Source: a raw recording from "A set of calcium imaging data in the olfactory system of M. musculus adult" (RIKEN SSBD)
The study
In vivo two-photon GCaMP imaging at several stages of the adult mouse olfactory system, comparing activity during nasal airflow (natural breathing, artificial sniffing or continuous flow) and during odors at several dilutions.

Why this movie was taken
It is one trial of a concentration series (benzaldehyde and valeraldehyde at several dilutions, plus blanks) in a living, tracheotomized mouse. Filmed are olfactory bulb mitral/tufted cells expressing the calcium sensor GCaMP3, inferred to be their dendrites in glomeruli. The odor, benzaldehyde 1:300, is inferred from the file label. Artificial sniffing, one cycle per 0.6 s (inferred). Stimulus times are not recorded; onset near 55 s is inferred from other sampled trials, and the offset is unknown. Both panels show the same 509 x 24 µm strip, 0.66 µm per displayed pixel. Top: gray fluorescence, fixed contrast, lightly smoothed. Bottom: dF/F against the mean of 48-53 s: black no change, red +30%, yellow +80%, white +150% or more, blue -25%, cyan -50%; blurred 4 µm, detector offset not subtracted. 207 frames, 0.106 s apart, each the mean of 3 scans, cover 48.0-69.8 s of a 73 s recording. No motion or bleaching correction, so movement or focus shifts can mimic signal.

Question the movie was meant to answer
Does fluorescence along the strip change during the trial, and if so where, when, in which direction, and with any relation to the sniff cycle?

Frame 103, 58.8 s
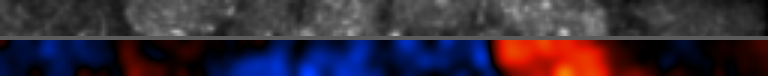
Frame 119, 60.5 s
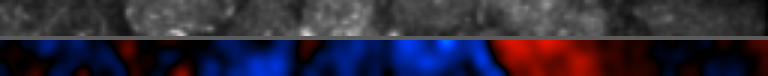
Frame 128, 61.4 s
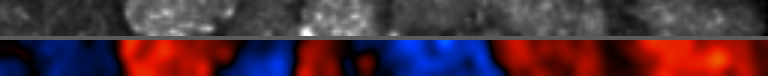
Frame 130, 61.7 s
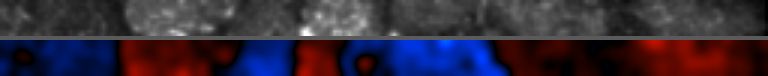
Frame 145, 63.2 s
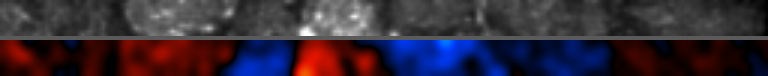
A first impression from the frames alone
Synchronous off-burst in weakly tuned glomeruli about 6 s after onset, repeated with decreasing size. Frames: three glomeruli barely driven by odor brighten together at 61.4 s (up to about +27%) as the late glomerulus loses its drive; the early responders stay below baseline. Per the notes, the large rounded glomerulus repeats at 62.0, 62.6 and 63.1 s with shrinking peaks, and the same switch occurs in other odor trials but not in the blank. Inference: release from lateral or odor-evoked suppression on the first odor-free sniffs. Alternatives are a pressure step at valve closure acting on mechanosensitive sensory neurons, or true receptor off-responses.

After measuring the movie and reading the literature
Quiet glomeruli flare when the odor stops
In one mouse, when a smell apparently ends, several olfactory bulb glomeruli that were quiet or dimmed during it brighten within about one to three sniffs, each in its own way, and this was not seen at the end of the one no-odor trial.

What causes this event could not be tested: there is no valve, flow or odor trace, no varied odor duration, no axon movie and no repeat. What follows is a well-measured response with an open mechanism.

In a mouse apparently on a fixed 0.6 s artificial sniff, benzaldehyde 1:300 drives two glomeruli early and one late. At about 61.2 s the picture changes within a sniff. The large rounded glomerulus rises from -7 to +26%, the one beyond the late responder from +2 to +36%, and the left of the mid-strip glomerulus from -6 to +15%, while the late responder collapses over two sniffs and the early ones stay below baseline. All 18 sub-regions of the three areas rise, and the change survives averaging over two sniffs. Three-scan frame averaging could hide order below 0.1 s but could not create the event. Movement is about half a micron here, and larger in valeraldehyde 1:100.

The first reader's "shrinking burst" does not hold. The far glomerulus decays and later climbs again, the rounded one peaks on the second sniff, and the mid-strip side makes a growing, lasting step. The rounded one had also responded at onset.

Across four odor movies, 21 of 27 region-trials not excited at odor end rise within three sniffs and 14 of 27 overshoot baseline. All six failures are the two early responders. In the single blank 0 of 8 rise, although its valve appears to switch at the same times, so a bare pressure step is unlikely. The blank has its own plateau, and the far glomerulus dips after it, so it is not stimulus-free.

I favour a mixture of release from suppression or adaptation and falling residual odor (about 0.5, inference). Suppressed regions rise in 16 of 21 cases. With valeraldehyde 1:100 the late glomerulus fires, shuts down, and fires again to +98% after offset, but stays on at 1:300, as a concentration window predicts; non-monotonic glomerular output is documented.

Several measurements go against me. Flat regions overshoot more often (5 of 6) than suppressed ones (9 of 21), and deeper suppression goes with less overshoot, against simple rebound. The rounded glomerulus ignores the blank, against trace odor for it. The far glomerulus does not return at its resting sniff phase. Lateral inhibition from the late glomerulus is neither shown nor excluded; glutamate imaging argues against lateral inhibition as the usual cause of suppression.

Off-responses are already known in occasional mitral cells and juxtaglomerular neurons. What remains new is the simultaneous, glomerulus-by-glomerulus view in one mouse. The source paper, which may plot it, was not readable.

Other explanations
(1) Lateral inhibition released when E shuts off (first reader): about 0.2 as main cause. For: coincidence within about 0.1 s. Against: A and F are already up while E is still +31 to +38% (slow GCaMP3 decay weakens this); in Val100 areas recover while E rises; overshoot does not follow depth of suppression. Needs silencing of E: not possible here.
(2) Valve or pressure step on mechanosensitive neurons: about 0.05 as sole cause. 0 of 8 blank ROIs rise; F in the blank instead falls to about -11% afterwards. Assumes the blank used the same valve times, suggested by its plateau from about 55.5 to 61.5 s but not recorded. N is one blank. A flow step acting on an odor-altered state is not excluded.
(3) Receptor-level off-response or end of odor inhibition of sensory neurons: about 0.2. Needs axon imaging.
(4) Movement or focus as main cause: about 0.03.
(5) Intrinsic mitral rebound: contributes at unknown level; the depth relation speaks against it as the main cause.

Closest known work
Nearest opened: PMC4219419: mouse mitral cells occasionally show off-responses, none in almost 1000 tufted cell-odor pairs. Same: output-neuron off-response. Left as new: several glomeruli followed at once at sniff resolution, with different forms after offset, including across dilutions, in one mouse.
PMC3578271 (opened): juxtaglomerular neurons with transient OFF calcium responses, shown to follow odor offset by varying duration. Differs: interneuron bodies; has the duration test lacking here.
PMC6397952 (opened): subset of mouse mitral/tufted cells signal concentration decrements on the next sniff. Differs: spikes, partial steps.
PMC11908152 (opened): mitral/tufted glomeruli with non-monotonic concentration responses; supports the concentration-window part. Passages read do not treat offset.
PMC8059884 (opened): mitral/tufted calcium suppression is nearly always mirrored in glutamate input, arguing against lateral inhibition as main cause of suppression.
PMC8127944 (opened): glomerular imaging; extends its window 1 s past the plume because inhibition can cause rebound in tufted cells.
PMC3610170 (opened): apparent offset responses from sniff bursts in awake mice; the rhythm here stays near 0.6 s, so that is unlikely.
PMC4672005, PMC9352350, PMC5517565, PMC12236928, PMC7073388 (opened): nothing matching in passages found.
Patterson 2013 (odor afterimage, PMC3761593): seen only as a reference in a check, not opened; a lead.

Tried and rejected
Phase correlation first failed on a library argument, rerun. Valve-only cause not supported by the blank. Duplicates, motion and gradient-linked brightening rejected as main cause. A common shrinking burst rejected. Overshoot growing with depth of suppression: came out opposite. Unmasked rhythm at resting phase: holds for A and C-left in Bz300, fails for F. Latency order of E against the others: within a frame or two, uninformative. Averaging: each frame is the mean of 3 scans (0.106 s) against a 0.6 s sniff, so sub-frame order is lost, but jumps survive two-sniff averaging (Bz300 A -7 to +27, F +1 to +23, C-left -9 to +19%) and sub-ROI splitting.

